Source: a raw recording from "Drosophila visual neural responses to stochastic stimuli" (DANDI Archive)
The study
The authors manipulate ion channel expression in single cell types of the fly's motion-detection circuit and ask how the timing of excitatory and inhibitory inputs relates to the speed tuning of the direction-selective T4 (light-edge) and T5 (dark-edge) neurons. Mi1 is one of T4's excitatory inputs.

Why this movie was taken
It is one of many recordings, collected to compare manipulated flies with controls. By its label (T4T5_GC6f_Mi1) this female fly is a genetic control: Mi1 driver, no manipulation. T4 and T5 in the optic lobe of the living fly express GCaMP6f (brighter when calcium rises), imaged by two-photon at 930 nm. Left: fluorescence. Right: dF/F against each pixel's 25th percentile in this clip, from -100% (black) to +849% (white). Visual stimuli were used in the session, but those shown during this clip are not stored. The clip covers 0-59.69 s (raw frames 1-780 of 12762), 4 raw frames averaged per frame, about 0.31 s apart at the stated 13 Hz. Contrast is fixed; scale and orientation are unknown. Frames were shifted for motion (532 raw frames moved back by over 8 px), so black margins, jumps and edge artefacts are possible; stripes or uniform flicker are probably stray stimulus light. Uneventful stretches are possible.

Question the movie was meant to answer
Does T4/T5 calcium fluorescence change during this minute in a control fly, and if so where and when, as distinct from movement or stray light?

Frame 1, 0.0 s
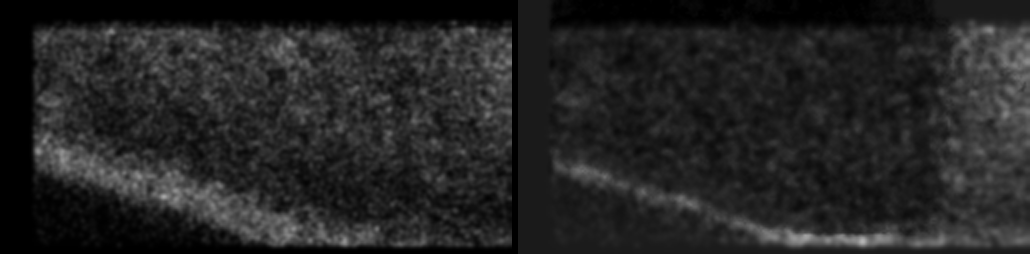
T4 and T5 are the first strongly direction-selective neurons in the fly's ON and OFF motion pathways. From other work, T4 dendrites in medulla layer 10 collect excitation from cells such as Mi1 plus differently timed inhibition, T5 dendrites do the equivalent in the lobula, and both send axons to four direction-specific layers of the lobula plate. Motion in a cell's preferred direction makes these inputs reinforce one another, depolarising the cell and admitting calcium, which GCaMP6f reports within a few hundred milliseconds. The wider study alters channels in single cell types to test how input timing sets speed tuning; this control's Mi1 cells should be unaltered.

At the start, T4/T5 neurites give only dim, grainy baseline fluorescence across most of the tissue, with a denser oblique band along one margin. The band could be a neuropil layer or its border, but the frame does not identify it. No discrete group of terminals stands out as active. The raised dF/F is a thin line along the band's outer edge, as expected if the tissue sits slightly off its usual position, and a block with a straight vertical boundary that crosses tissue without following anatomy, probably from motion-shift padding lowering the baseline. Neither is evidence of calcium entry.

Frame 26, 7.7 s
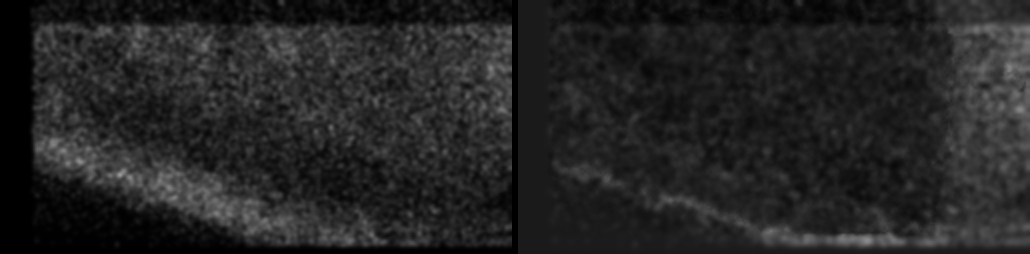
T4 and T5 show no strong calcium response over these eight seconds. The band and nearby neurites brighten slightly at 0.3-0.6 s and settle again, but no cluster of terminals stands out and then decays, as a large GCaMP6f transient would. T4/T5 respond mainly to edges moving in their preferred direction [PMC5582866], so this quiet would fit a period without effective motion for the cells in view. The stimulus is unknown, however, and weak responses could be lost in the noise.

The straight-edged block now looks more clearly non-neural: it vanishes at 0.6-0.9, 1.5, 2.8-3.4 and 4.9 s, just as the registered image shifts and that strip of tissue goes dark, then returns with it. Calcium leaving neurites would not respect such a boundary. The line along the band's outer edge is fainter and more jagged by 7.7 s while the band itself keeps its brightness, which suggests a small displacement of the tissue rather than falling calcium.

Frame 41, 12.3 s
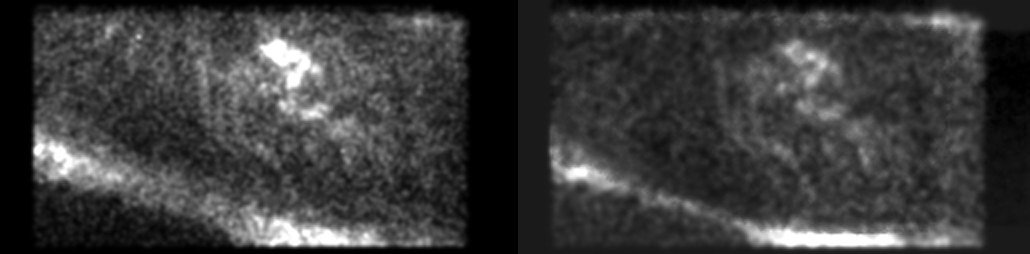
T4/T5 calcium rises as a local wave that sweeps through the tissue, the first clear response in this clip. The band and interior brighten modestly from about 8.3 to 10.5 s and ease back. At 11.1 s bright streaks appear beyond the band's lower end, and by 11.7 s an irregular cluster has moved inward along a curved path; at 12.3 s it is nearing the tissue's upper border. Fine fibres appear between the cluster and the band, and the band's lower end brightens strongly at 12.0-12.3 s, with its upper end joining at 12.3 s.

T4/T5 are arranged retinotopically, so an edge crossing the visual field should recruit neighbours in turn. If the band is medulla layer 10, as I guess, it holds T4 dendrites, the fibres would be T4 axons and the curved path their terminals in a lobula plate layer.

The brain also jumps here, with seams at 11.4-11.7 s. Yet a second control fly of this dataset shows the same band stretch, fibres and travelling cluster at the same times in perfectly still tissue. A shared moving stimulus driving calcium entry is therefore the likeliest cause.

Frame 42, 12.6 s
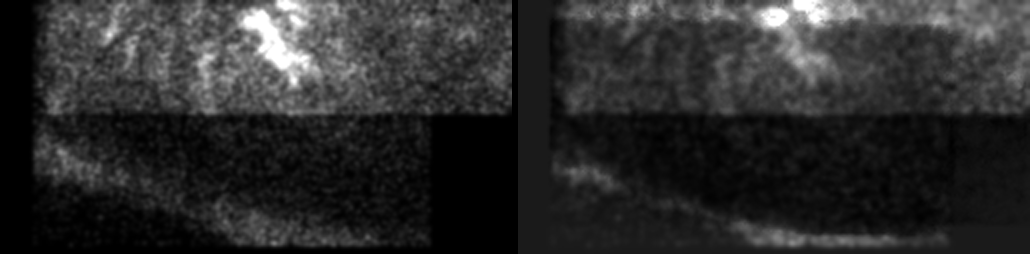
The active T4/T5 group is still strongly bright 1.5 s after the wave began, because the wave is still moving: its bright streak now lies against the tissue's upper border. A row of short, roughly parallel neurites beside it brightens as well, so activity is reaching neighbouring columns rather than lingering in one set. From other work, GCaMP6f signals fall by half within a few hundred milliseconds once calcium entry stops, so these neurites are probably still being driven. In the still control fly the matching group is in the same phase, moving toward its own upper border.

The darkening of the lower tissue is not inhibition or calcium clearance. It stops at a straight seam and dims band and background together, as expected if most of the averaged raw frames were shifted away and contributed only black margin there. The band's calcium is therefore unmeasured now, although its rise at 12.0-12.3 s, seen in tissue then fully in view, stands. The most extreme dF/F lies along the image edge, where padding lowers the baseline and exaggerates the change.

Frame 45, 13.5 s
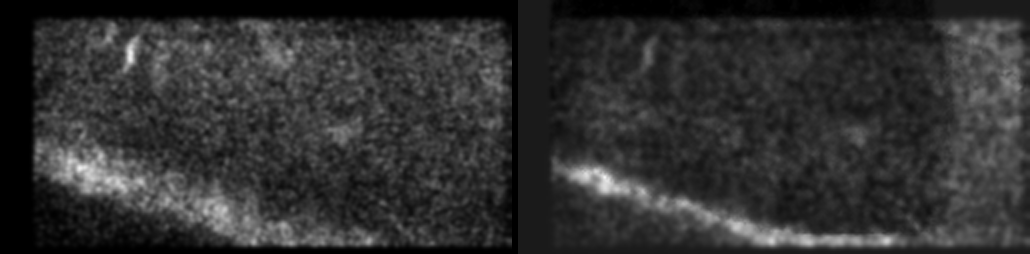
The T4/T5 calcium wave leaves this stretch of tissue, and the neurites it passed through dim behind it. The cluster is intense at 12.9 s with its brightest part at the upper border, and by 13.2-13.5 s only a faint patch is left. Where the patch stays in view it falls from more than twice its resting brightness to near rest within about a second, which suits GCaMP6f decay. The exit into black margin as the brain jumps back hides the rest, so the end of the wave is only partly measured. In the still control fly the matching group also moves out past its upper border between 12.9 and 13.5 s.

A thin neurite nearby stays bright through the jump and keeps its place in the tissue. It had brightened together with the wave, so its cell is probably still holding raised calcium.

The marginal band returns with the tissue and its upper end is brighter than at rest in raw fluorescence, perhaps a last part of the response. Its strongest dF/F still follows the outer edge, where a small displacement exaggerates it.

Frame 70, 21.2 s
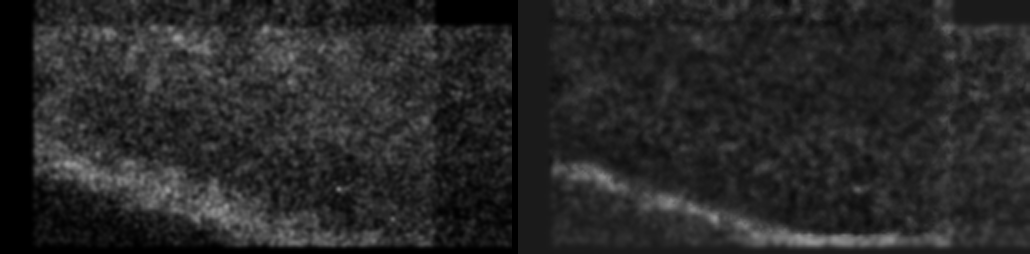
T4 and T5 fall back toward rest after the wave. The thin neurite fades in place: it loses about half its extra fluorescence by 14.2 s and is near baseline by about 15.5 s, while its part of the tissue stays in view. That gradual loss in a fixed shape fits calcium clearing and GCaMP6f unbinding better than a process slipping out of focus.

The lower-middle part of the marginal band then brightens modestly in raw fluorescence, from about 17 s to a peak near 19.4 s, roughly half again its resting level, and is lower again by 21.2 s. The tissue holds nearly the same position for most of this time, so a weak, slow rise in calcium is possible, though a small change in depth would look similar. Interior neurites stay dim and show only small specks.

The band's high dF/F along the outer edge persists throughout and reflects a sustained displacement. The straight-edged darkening and its partial return reflect motion-shift padding, not inhibition and recovery.

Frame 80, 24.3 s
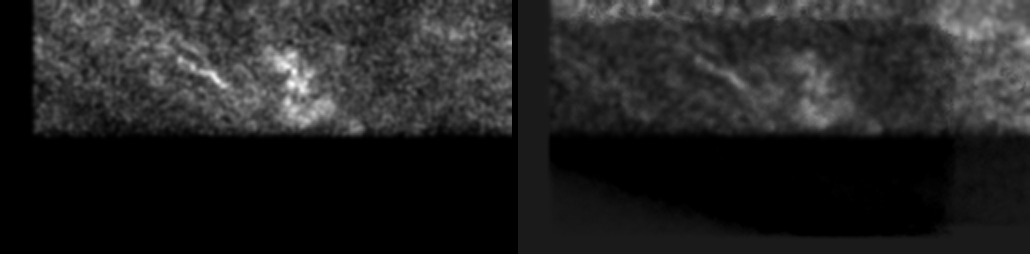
A second wave of T4/T5 calcium crosses the tissue, along the same curve and in the same direction as the first. Until 22.8 s the cells stay near baseline, apart from a thin neurite that shows at 21.8 s and soon fades. At 23.4 s a bright spot appears beyond the band's lower end; by 23.7 s activity has moved inward as an oblique streak, and by 24.3 s it is a branched patch beside a sharp neurite, closer to the upper border. Its successive positions almost retrace the first wave's path, as expected if another moving edge recruits the same retinotopic row of terminals.

The band does not brighten at 23.4-23.7 s, when it is still in view, unlike the first wave. T4 and T5 end in the same lobula plate layers but have dendrites in different neuropils [PMC6338461], so the second wave may be mainly T5 responding to a dark edge. That is a guess.

The brain jumps again, but other flies of this dataset light up at the same moment, some with little movement. The still control responds hardly at all here, perhaps because its plane differs. The band's later absence is black margin, not silence.

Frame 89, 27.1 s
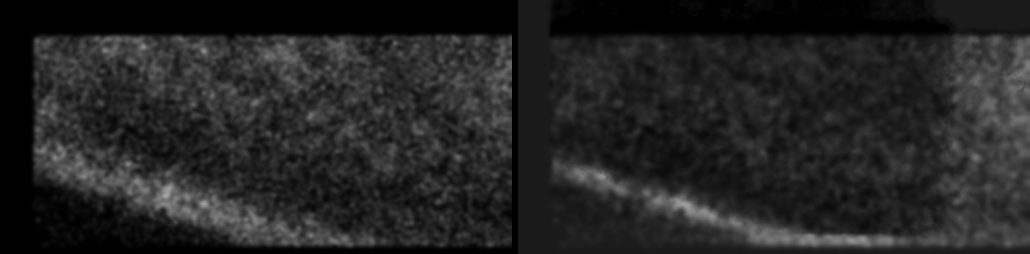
The second T4/T5 wave peaks and decays, this time with the decay visible in place. The patch and the neighbouring neurite are brightest at 24.6 s; the patch then loses about half its extra fluorescence by roughly 25.0 s and most of it by 25.5 s, while the tissue stays in nearly the same displaced position. Its brightest part also slides to the upper border by 25.2 s, as the first wave's did. A fall over a few hundred milliseconds suits GCaMP6f after calcium entry stops, and it comes before the brain returns at 25.8 s, so the return does not cause it.

A faint diffuse patch remains through 26.5 s and is barely distinguishable by 27.1 s. It lies where a similar faint patch was visible from the first seconds of the clip, so most of it is probably resting fluorescence of a densely labelled arbor, with a little GCaMP6f signal still decaying.

The marginal band reappears with the tissue at its earlier modest raw brightness, so its return is not a response.

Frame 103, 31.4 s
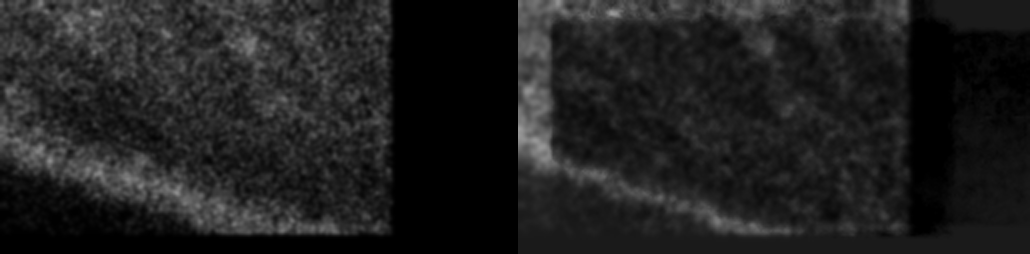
T4 and T5 stay near their resting calcium level through this interval, with no group of neurites brightening and then decaying. A faint interior patch is intermittently distinguishable and stands out slightly more at 31.4 s, having moved with the tissue. Its persistence for many seconds fits a weakly fluorescent, densely labelled arbor better than leftover GCaMP6f decay or a new response.

The tissue is nearly steady until 29.8 s, then shifts at 30.8 s and again by 31.4 s. The strong dF/F along two image borders appears with these shifts, while raw fluorescence there stays modest, so it reflects padded baseline pixels, not calcium entry. The marginal band also stays modest in raw signal.

Unlike the two earlier jumps, this one brings no bright neurites into view. Displacement of the brain therefore does not by itself light up these arbors, which supports reading the two earlier episodes as real activity.

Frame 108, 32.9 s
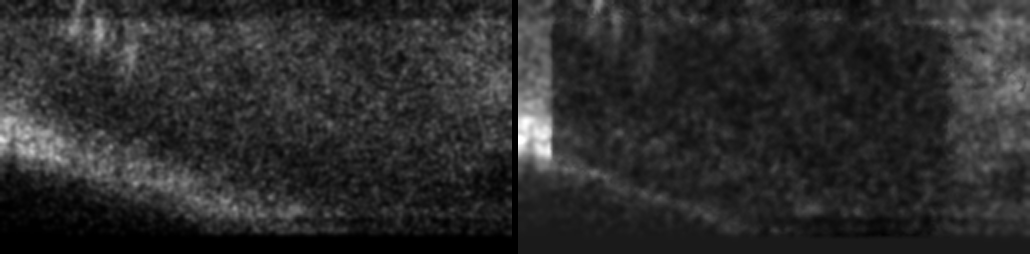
A small group of T4/T5 neurites brightens over about a second, probably from calcium entry. Two or three short, roughly parallel processes near the tissue's upper border are faint at 32.0 s, clearer at 32.3 s and distinct in raw fluorescence by 32.9 s. The nearby upper end of the marginal band brightens over the same period. Most of this rise happens while the tissue is nearly still in-plane, so a sudden jump cannot explain it.

Slow drift in depth could still mimic such a rise. Against that, other flies of this dataset, another Mi1 control among them, brighten at 32.3-33 s too, which points to a stimulus event shared between recordings. The modest rise at 8.3-10.5 s came about 24 s earlier and may be an earlier presentation of the same event. Parallel processes would suit columnar T4/T5 fibres, but their identity is a guess.

The straight-edged dF/F blocks still reflect padded baselines, exaggerating the band end's rise.

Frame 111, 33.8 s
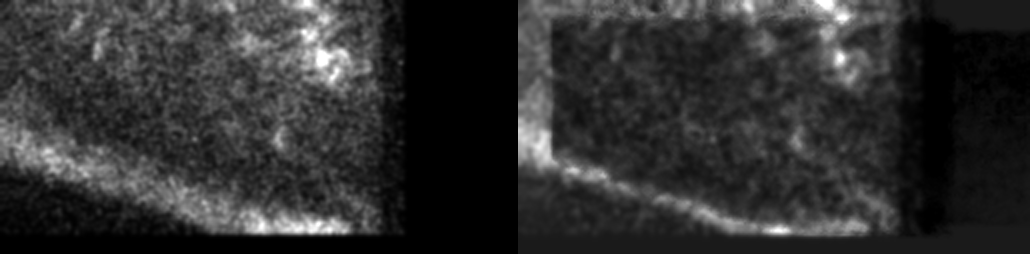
A third wave of T4/T5 calcium begins, and this one enters from the opposite side. A bright, irregular cluster appears at the upper border at 33.5 s and has extended inward by 33.8 s, with a small isolated process deeper in the tissue; the first two waves ended at that border. The marginal band takes part: a bright stretch appears at its middle at 33.5 s and shifts toward its lower end by 33.8 s. Two sheets of neurites recruited in parallel and in the same order fit an edge now crossing the visual field in the reverse direction. Because the band responds, as in the first wave, I favour T4 and a light edge, though this rests on the band being medulla layer 10.

The parallel processes of 32.9 s blur at 33.2 s and return as smaller spots, as shifting tissue and changing activity could both produce. The brain jumps again, but another control held still shows its own interior spots moving off the upper border at about the same time, so movement is an accompaniment, not a sufficient cause.

The waves begin roughly 10-12 s apart, which a repeating stimulus would explain.

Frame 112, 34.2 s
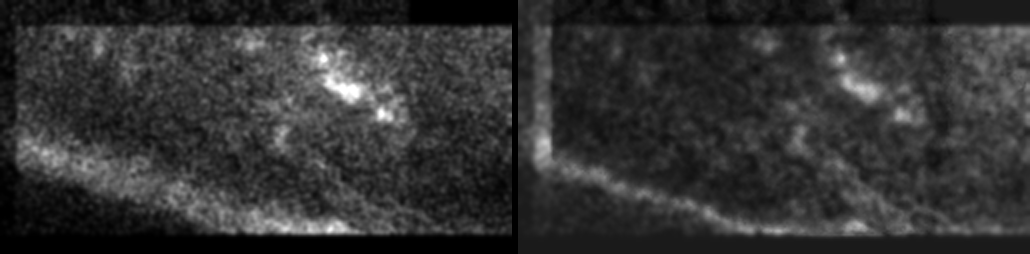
The T4/T5 wave has moved on along the curve: the active group is now an oblique row of separate spots, deeper than the cluster of 33.8 s and heading away from the upper border. The wave keeps its course through the return of the shifted field. Activity passing to successive terminals explains the changed outline more simply than a fresh optical section, since the row lies further along the same curve and the still control shows its interior group moving the same way.

Fine, roughly parallel processes also become visible between the small isolated process and the lower end of the marginal band, partly in tissue that was already in view. The first wave showed fibres in the same relation, joining cluster and band. They are probably T4 axons carrying the response from the band's dendrites toward the terminals, filling with calcium as they do so; this identity is inferred from the layout.

The broad rise in dF/F beyond the cluster is tissue replacing black margin; its raw fluorescence is ordinary, so it is not a calcium response.

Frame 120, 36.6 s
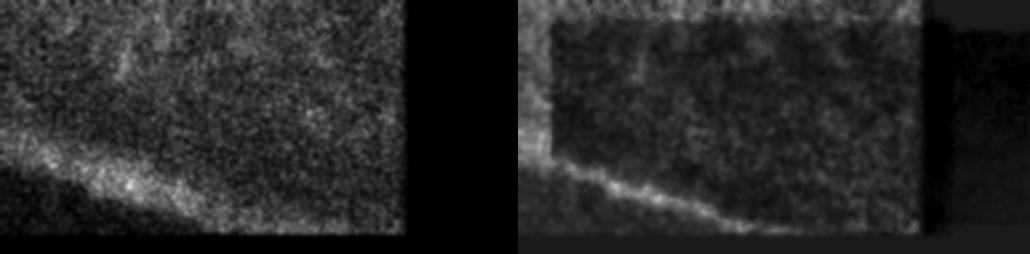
The third T4/T5 wave runs to the far end of the curve and ends there between 34.8 and 35.1 s. At 34.5 s its brightest part has moved to the end opposite where it entered, at 34.8 s only that end is still lit, and by 35.1 s a faint patch remains. Terminals dim in the order they were lit, as a retinotopic array should when an edge has passed, with GCaMP6f decaying behind it. The isolated process and fine parallel fibres fade with it. In the still control the interior group and the far part of the band light up at 34.2-35.1 s, moving in this direction.

From 35.4 s the neurites are dim and unstructured, probably at resting calcium. By 36.6 s a short interior neurite and the middle of the marginal band begin to stand out in raw fluorescence during another shift. The dark strip beyond the straight edge is unmeasured tissue, not inhibited neurons.

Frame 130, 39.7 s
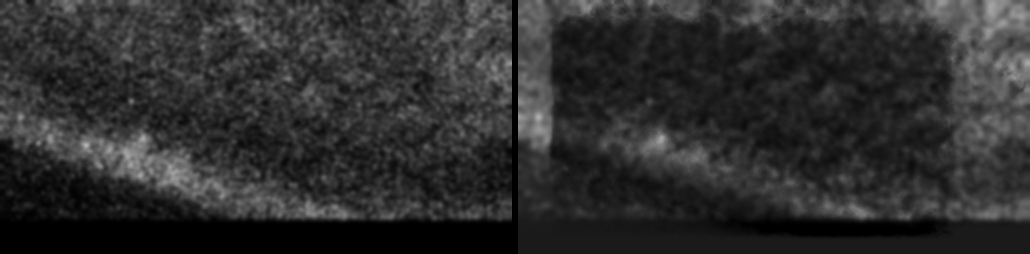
The middle of the marginal band brightens and decays, a local T4/T5 calcium transient with its shape largely held in place. Raw fluorescence there rises from 36.3-36.6 s, roughly doubles by 37.5 s and loses about half of that gain by about 39 s, although the stretch is still raised at 39.7 s. Neighbouring stretches change far less. The short interior neurite rises with it, is brightest near 37.2 s and is faint by 38.5 s, as linked dendrite and axon signals could be.

The tissue shifts at 37.5-38.2 s and back by 38.8 s, so movement may colour the time course. But in the control whose tissue is still, a stretch in the middle of its band brightens from 36.9 s and is gone by about 38.5 s. A shared stimulus is therefore the likelier cause. Unlike the waves, this activity does not travel; it would suit a stimulus confined to one part of the visual field, but that is a guess.

At 39.7 s the hidden tissue returns at ordinary raw brightness, so its high dF/F reflects padded baseline, not calcium entry.

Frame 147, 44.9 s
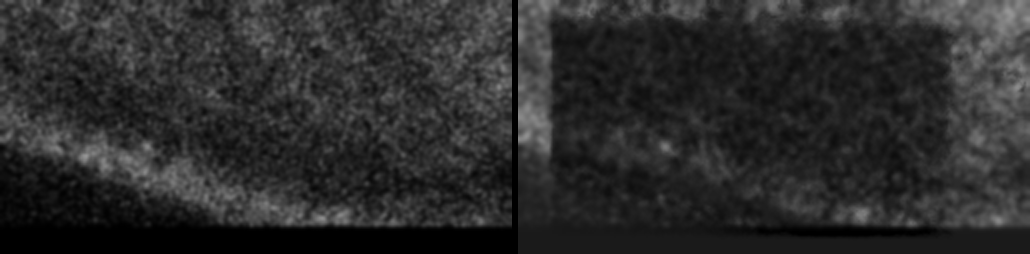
T4 and T5 settle toward a quiet baseline, and no new group of neurites responds. The middle of the marginal band loses the remainder of its raised fluorescence, most of it by about 42 s, and flickers near rest afterwards. This tail is slower than GCaMP6f decay after a brief burst. Some T4/T5 cells may still have been weakly driven, or the brain may have been settling in depth after its shift at 39.4 s; the frames cannot separate these.

A small spot on the band's inner edge can be made out on and off, weakly, which suits a fixed bright process better than a response. Another spot at the tissue's upper border stands out at 41.5 s and then fades, too small and too near the edge to interpret.

The tissue drifts only slightly in-plane and the neurons stay quiet. Other recordings of the dataset are mostly quiet over the same seconds, so this probably reflects a gap between effective stimuli.

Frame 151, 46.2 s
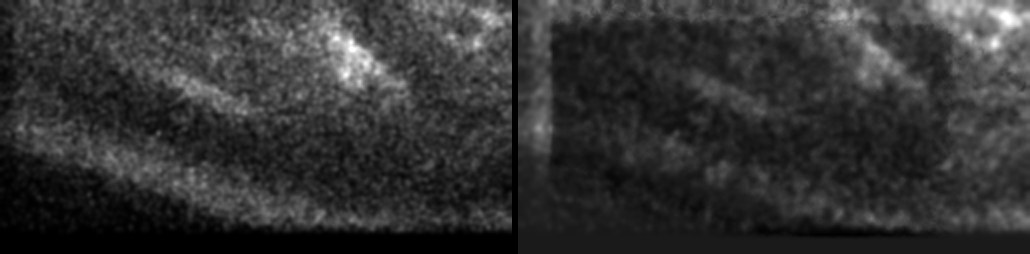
A fourth wave of T4/T5 calcium enters at the upper border and moves inward, in the same direction as the third. A thin neurite appears at 45.5 s, a bright spot with an oblique tail stands at the upper border at 45.8 s, and by 46.2 s the activity has spread deeper as a broader patch. The shift of the field at 45.2 s comes first, but shifts alone, as at 30.8 s, did not light up these arbors. Spots in the returning corner are also strong in raw fluorescence, so padding cannot explain them entirely.

The marginal band stays in place and in view yet does not brighten, whereas the third wave recruited it. A separate oblique process between band and patch lights up instead. As in the second wave, this would fit T5 cells, whose dendrites lie in the lobula, responding to a dark edge; T4 dendrites in the band would then stay quiet. The identity of the oblique process is a guess.

This wave follows the last by about 12 s, in keeping with a repeating series of edges. The selective change also argues against stray light.

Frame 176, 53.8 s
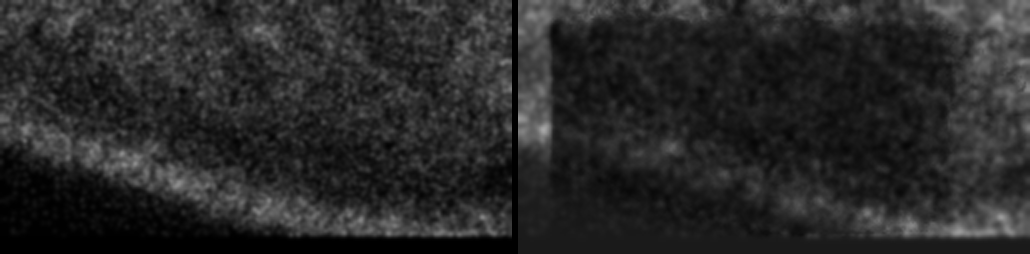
The fourth T4/T5 wave travels further along its curve and is over by about 47.4 s. At 46.5 s its brightest spots lie deeper than at 46.2 s, at 46.8 s they are weaker, and by 47.1 s only traces remain, as expected when the last terminals stop being driven and GCaMP6f decays. The deeper oblique process and the corner spots are lost with it. Two other flies of this dataset, one a Mi1 control, are active at about 47 s with activity moving the same way; the still control is not, perhaps because its plane holds few responding processes.

The marginal band looks a little brighter and more compact as the tissue returns, a small change that may be focal.

From 48.6 s the tissue is nearly steady and no group of neurites responds. A small spot at the upper border stands out at 49.8 s and is barely detectable afterwards, too little to call calcium entry. The band only flickers, and the bright dF/F outside the straight edges remains a padding effect. The neurons are probably between effective stimuli, at resting calcium.

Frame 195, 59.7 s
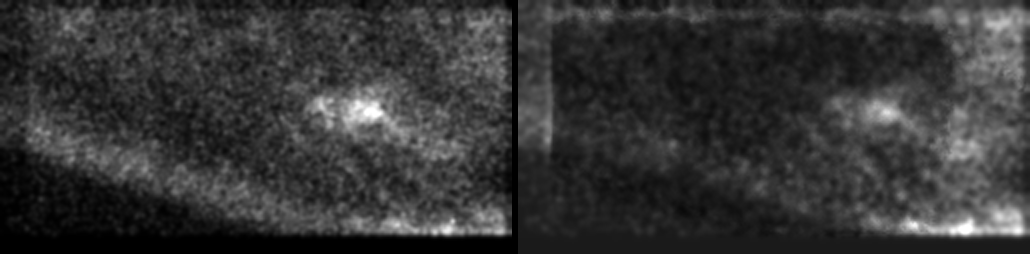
A fifth wave of T4/T5 calcium is crossing the tissue as the clip ends. The upper end of the marginal band rises first, from about 56.5 s to a peak near 57.8 s, about 25 s after its similar rise at 32.9 s, and a thin neurite shows at the upper border at 58.5 s. At 59.1 s a bright spot then appears on the far side of the tissue, grows into a streak at 59.4 s and has moved inward as an intense cluster with an oblique tail by 59.7 s. Spots at the band's lower end brighten with it.

This repeats the direction and band involvement of the first wave, whose first streaks appeared 48 s earlier at 11.1 s. The five waves ran inward, inward, outward, outward and now inward again, with the band active in the first, third and fifth. A 48 s cycle of light and dark edges in two directions would produce that order.

The field shifts only at 59.7 s, after the cluster has formed, so movement cannot have started it. Other flies of this dataset respond at 59.4-59.7 s as well. The clip ends before any decay.

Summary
T4 and T5 compute the direction of light-edge and dark-edge motion. From other work, differently timed inputs, including excitation from Mi1 to T4, shape their responses to preferred motion, and the resulting calcium entry raises GCaMP6f fluorescence. T4 dendrites lie in medulla layer 10 and T5 dendrites in lobula layer 1, and both end in the same four lobula plate layers [PMC6338461]. In this clip T4/T5 neurites mostly stay at a dim resting level, with a denser marginal band that is probably medulla layer 10.

Five waves of calcium cross the tissue, at about 11.1-13.2, 23.4-25.5, 33.5-35.1, 45.5-47.4 and from 59.1 s to the end of the clip. Each is a cluster that travels along a curved path, probably a lobula plate layer. The first, second and fifth run toward the upper border, the third and fourth away from it. The band brightens along with the first and third waves, and at its lower end with the fifth, but not with the second (while in view) or the fourth. Fine fibres link cluster and band in the first and third. Smaller local rises occur at 8.3-10.5, 32.0-32.9 and 56.5-58 s, and the middle of the band brightens from 36.3 s, peaks at 37.5 s and settles by about 42 s.

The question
Yes, most probably. T4/T5 fluorescence changes in raw signal as well as dF/F, locally and in sequence: compare the quiet tissue at 0.0 s with the cluster at 12.3 s, the oblique row at 34.2 s and the cluster at 59.7 s. Large brain movements accompany most waves, and the straight-edged blocks of dF/F at 0.0, 32.9 and 39.7 s only reflect padded baselines. Movement is nevertheless not a sufficient cause. Another Mi1 control whose tissue does not move shows the first wave, the third wave and the mid-band transient at the same times, and other flies of the dataset share the second, fourth and fifth. Some neurites are also seen to decay in place, at 13.5-15.5 and 24.6-25.5 s, and a shift at 30.8 s lit up nothing. Stray light is unlikely, because neighbouring tissue stays dim. The shared timing points to a common visual stimulus, but its identity is inferred, since it is not stored. Movement still distorts the outlines and amplitudes.

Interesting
First, waves with and without the band alternate. If the band is medulla layer 10, waves one, three and five are T4 responses to light edges, and two and four are T5 responses to dark edges. I hold this with moderate confidence, least for the second wave because the band soon left view. Stimulus logs, or expression in T4 alone, would test it.

Second, the same curve is followed in both directions, and the first wave's pattern returns after 48 s. This fits a repeating cycle of light and dark edges moving in two opposite directions, mapped retinotopically. The direction reversal is firm; the cycle rests on one repeat. Aligning the whole session with the stimulus would settle it.

Third, the brain moves during most waves, in this fly and in some others. The fly may be reacting to the same edges that drive T4/T5. A camera on the fly, and a calcium-insensitive second fluorophore, would show how much of each signal movement contributes.

